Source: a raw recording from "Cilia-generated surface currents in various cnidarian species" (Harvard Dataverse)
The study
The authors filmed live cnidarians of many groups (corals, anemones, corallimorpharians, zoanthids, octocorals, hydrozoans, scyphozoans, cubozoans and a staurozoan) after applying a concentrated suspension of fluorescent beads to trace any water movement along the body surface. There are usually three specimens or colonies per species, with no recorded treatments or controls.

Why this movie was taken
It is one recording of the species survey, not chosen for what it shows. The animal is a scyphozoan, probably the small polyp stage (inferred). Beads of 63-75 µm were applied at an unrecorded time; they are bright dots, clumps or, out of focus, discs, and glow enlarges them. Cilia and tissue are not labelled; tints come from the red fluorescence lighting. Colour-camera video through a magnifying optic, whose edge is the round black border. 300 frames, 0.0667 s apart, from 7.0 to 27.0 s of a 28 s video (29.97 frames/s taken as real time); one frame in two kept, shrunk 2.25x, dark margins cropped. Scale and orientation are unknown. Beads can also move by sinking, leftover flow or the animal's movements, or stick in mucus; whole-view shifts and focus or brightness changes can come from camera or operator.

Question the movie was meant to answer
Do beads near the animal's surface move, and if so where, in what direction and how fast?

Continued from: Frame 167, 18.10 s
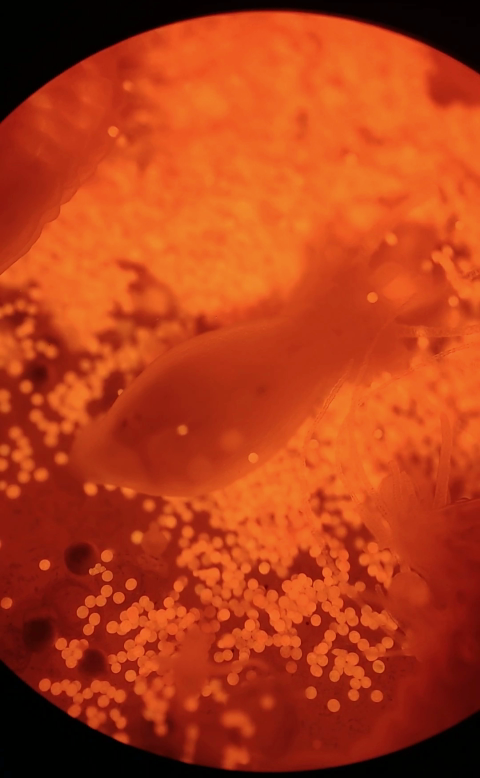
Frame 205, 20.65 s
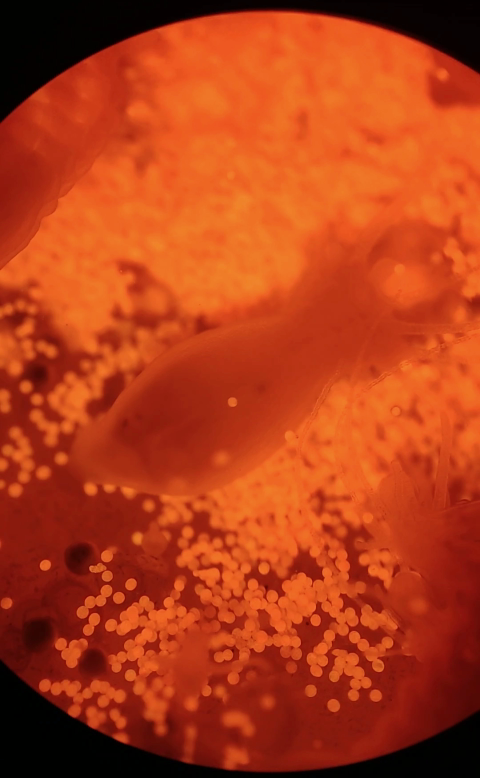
The polyp still moves water steadily toward its presumed oral end, but a layer higher up now clearly goes another way. The sharp bead on the foot half gains about five and a half widths in 2.55 s, a steady two or so per second, and the near-side bead about four. Meanwhile two diffuse beads nearby drift roughly two widths toward the near flank and slightly back toward the foot, while trunk and settled beads hold still, so shaking or parallax does not explain it. If they lie above the animal, as their blur suggests, this weakens the idea of one wide mouthward current and favours drive at the epidermis, probably by cilia with some recirculation or drift above.

Past the narrowing the flow picks up again. The two beads that had crept through it at just over two widths per second pass out along the rim of the oral tissue at four to five, so this rim is probably strongly driven, or the water is squeezed around it. Another bead quickens only from about one to nearly two as it crosses the rounded tissue and blurs. That tissue becomes more clearly domed, perhaps by slow muscle action or opening, while the tentacle tip draws a further width inward. Capture is not visible.

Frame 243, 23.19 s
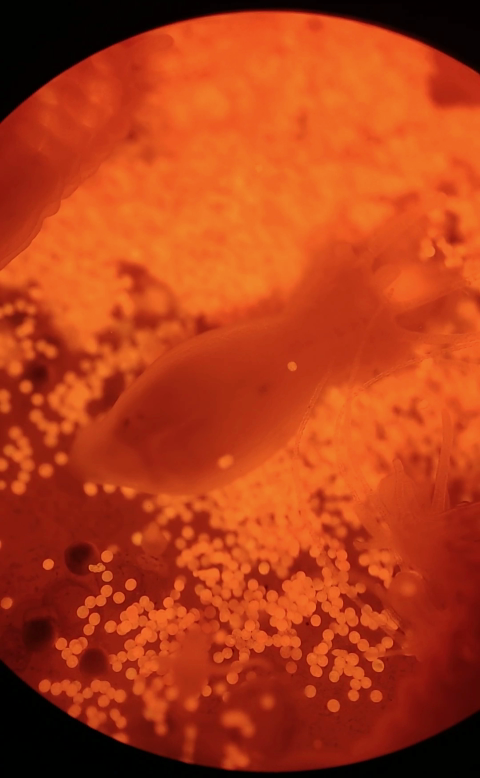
The polyp is still driving water toward its presumed oral end, and the layered flow reappears in individual beads. The sharp mid-body bead gains about six and a half widths in 2.54 s, quickening from just over two to at least three per second while the trunk holds still. The diffuse bead on the foot half stops its earlier sideways and backward drift, sharpens into a pair, and late on edges about half a width mouthward. It has probably sunk nearer the epidermis and begun to be entrained, as ciliary drive from below would produce.

At the oral end, the domed outline disappears within about a second and a wedge-shaped gap opens between strands. Tentacle or oral muscle probably repositions this tissue, so the doming was transient. The bead crossing there slows from about two widths per second to under one as it reaches the rim cluster. Weak flow or mucus could slow it; I see no ingestion. Tissue of one presumed neighbour also extends farther into view.

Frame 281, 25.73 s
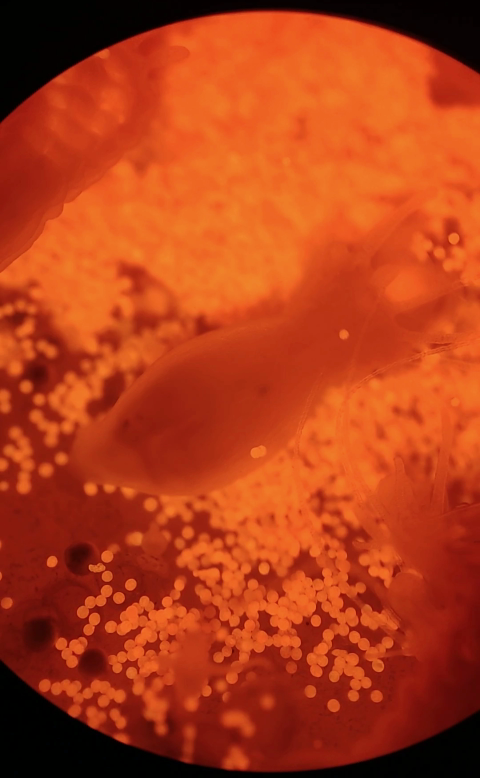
The polyp's surface flow now draws in the bead pair that had been drifting above the foot half. The pair quickens from about 0.8 to nearly two widths per second toward the presumed oral end, and its two beads separate more clearly in focus. This supports my suggestion that it sank into a layer driven from the epidermis, probably by cilia. A bead off the body gains only about half a width in 2.54 s, so general drift there is much weaker.

Farther along, the sharp bead holds about three widths per second until roughly 24.9 s, then falls below one on reaching the narrowing, where earlier beads braked. Because the pair is accelerating meanwhile, the drive has not failed. Spreading flow, weaker cilia or contact with tentacles or mucus could slow the bead there.

The trunk does not contract. Beads at the oral end rearrange, without visible ingestion, and a lobe of one presumed neighbour extends by over a bead width, probably through slow muscle action.

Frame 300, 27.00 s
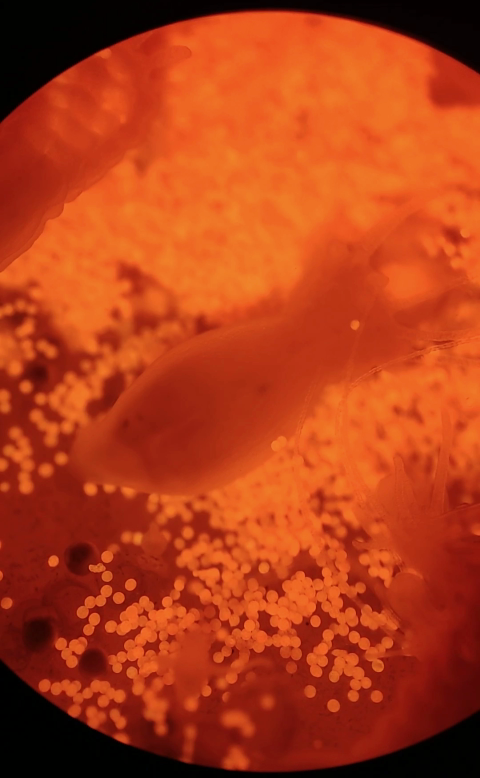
The polyp is still moving water toward its presumed oral end, and the slowdown at the narrowing is not a trap. The bead that had braked there keeps going for about one and a half widths in 1.27 s, at a little over one width per second. I therefore now favour weaker or spreading flow over mucus or tentacle capture.

The paired beads gain about two widths at a steady one and a half or so per second. Their earlier acceleration has levelled off, and their path runs shallower than the body axis, taking them to the near margin. Some water may be leaving the flank there, or they may be riding higher up. The settled beads and trunk hold still.

At the oral end, beads move about a width outward beyond the rim tissue, which changes outline slightly, and none visibly enters a mouth. Sustained, body-following, layered flow over 20 s best fits epidermal ciliary drive, but the cilia remain inferred, and background currents and feeding remain unresolved.

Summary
The animal, probably a scyphistoma, carries water along its body from the presumed foot toward the presumed oral end, most likely by beating epidermal cilia. Beads cross the body wall from 7.0 s while the trunk neither contracts nor bends. They are drawn around the foot and along the opposite flank at 8.54 s, a route other particles follow by 12.15 and 18.10 s. Beads at different heights slide past one another at 10.01–10.55 s, revealing a sheared layer. The flow outlasts a shake of the view (about 9.6–13.5 s, strongest near 10.7 s).

Beads slow where the body narrows, from about 9 s onward, and some then speed up again along the oral rim (9.14–10.55 s, 19–20 s). Early beads often make four to seven bead widths per second and later ones mostly one and a half to three, so the drive persists, but some fading cannot be excluded. A tentacle sweeps slowly inward over the oral region from about 13 to 21 s, and the oral tissue domes transiently near 20.65 s, probably by muscle. By 27.00 s few beads remain over the polyp, and no ingestion is visible.

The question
The movie largely answers it. Beads near the surface clearly move along the body from presumed foot to presumed oral end (7.00–9.47 s), and this continues to 27.00 s. Speeds range from under one to about seven bead widths per second, roughly 0.05–0.5 mm/s, of the same order as flow measured over ciliated black corals (average 0.27–0.34 mm/s, PMC13319206).

Several findings favour ciliary drive. Paths around the foot repeat. Beads speed up as they come into focus near the body: one on the foot half goes from about half a width per second (12–14 s) to over three (22–23 s), and a pair does so at 23.19–25.73 s. Flow beside two neighbours runs along their own, differently angled bodies (10.55 s). Drift over the bead bed falls from about 1.3 to 0.6 widths per second while beads on the trunk still reach three. In recordings of the two other specimens, beads also run along the column toward the tentacle crown, which supports the orientation assumed here. The driver stays inferred, because cilia are invisible and no dead or ciliary-arrested control exists.

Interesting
1. The polyp's surface clears. About thirty beads over the trunk and narrowing at 7.00 s fall to three by 27.00 s, while settled beads nearby remain. Transport removes them, but few new beads arrive later, so supply also matters. This could be self-cleaning or delivery to tentacles; loss is clear, function uncertain. Test: compare live and freshly killed polyps, then beads with food.

2. Flow is fast on the trunk, slow at the narrowing and fast again on part of the oral rim. Successive beads brake at the narrowing (9, 11–12, 15.56, 25 s) and two later pass along the rim at four to five widths per second, so the narrowing is not a trap. Slower flow might give tentacles longer to catch prey. The pattern is fairly sure, its cause is not. Test: map flow in three dimensions, stain cilia, and film prey capture.

3. Water may recirculate above the polyp. A diffuse pair drifts sideways and slightly footward (20.65 s), then heads mouthward as it sharpens (23.19–25.73 s). Recirculation could bring particles past repeatedly; I am moderately sure of layering, but not of a closed loop. Test: track beads in side view, in still water, with an isolated polyp.

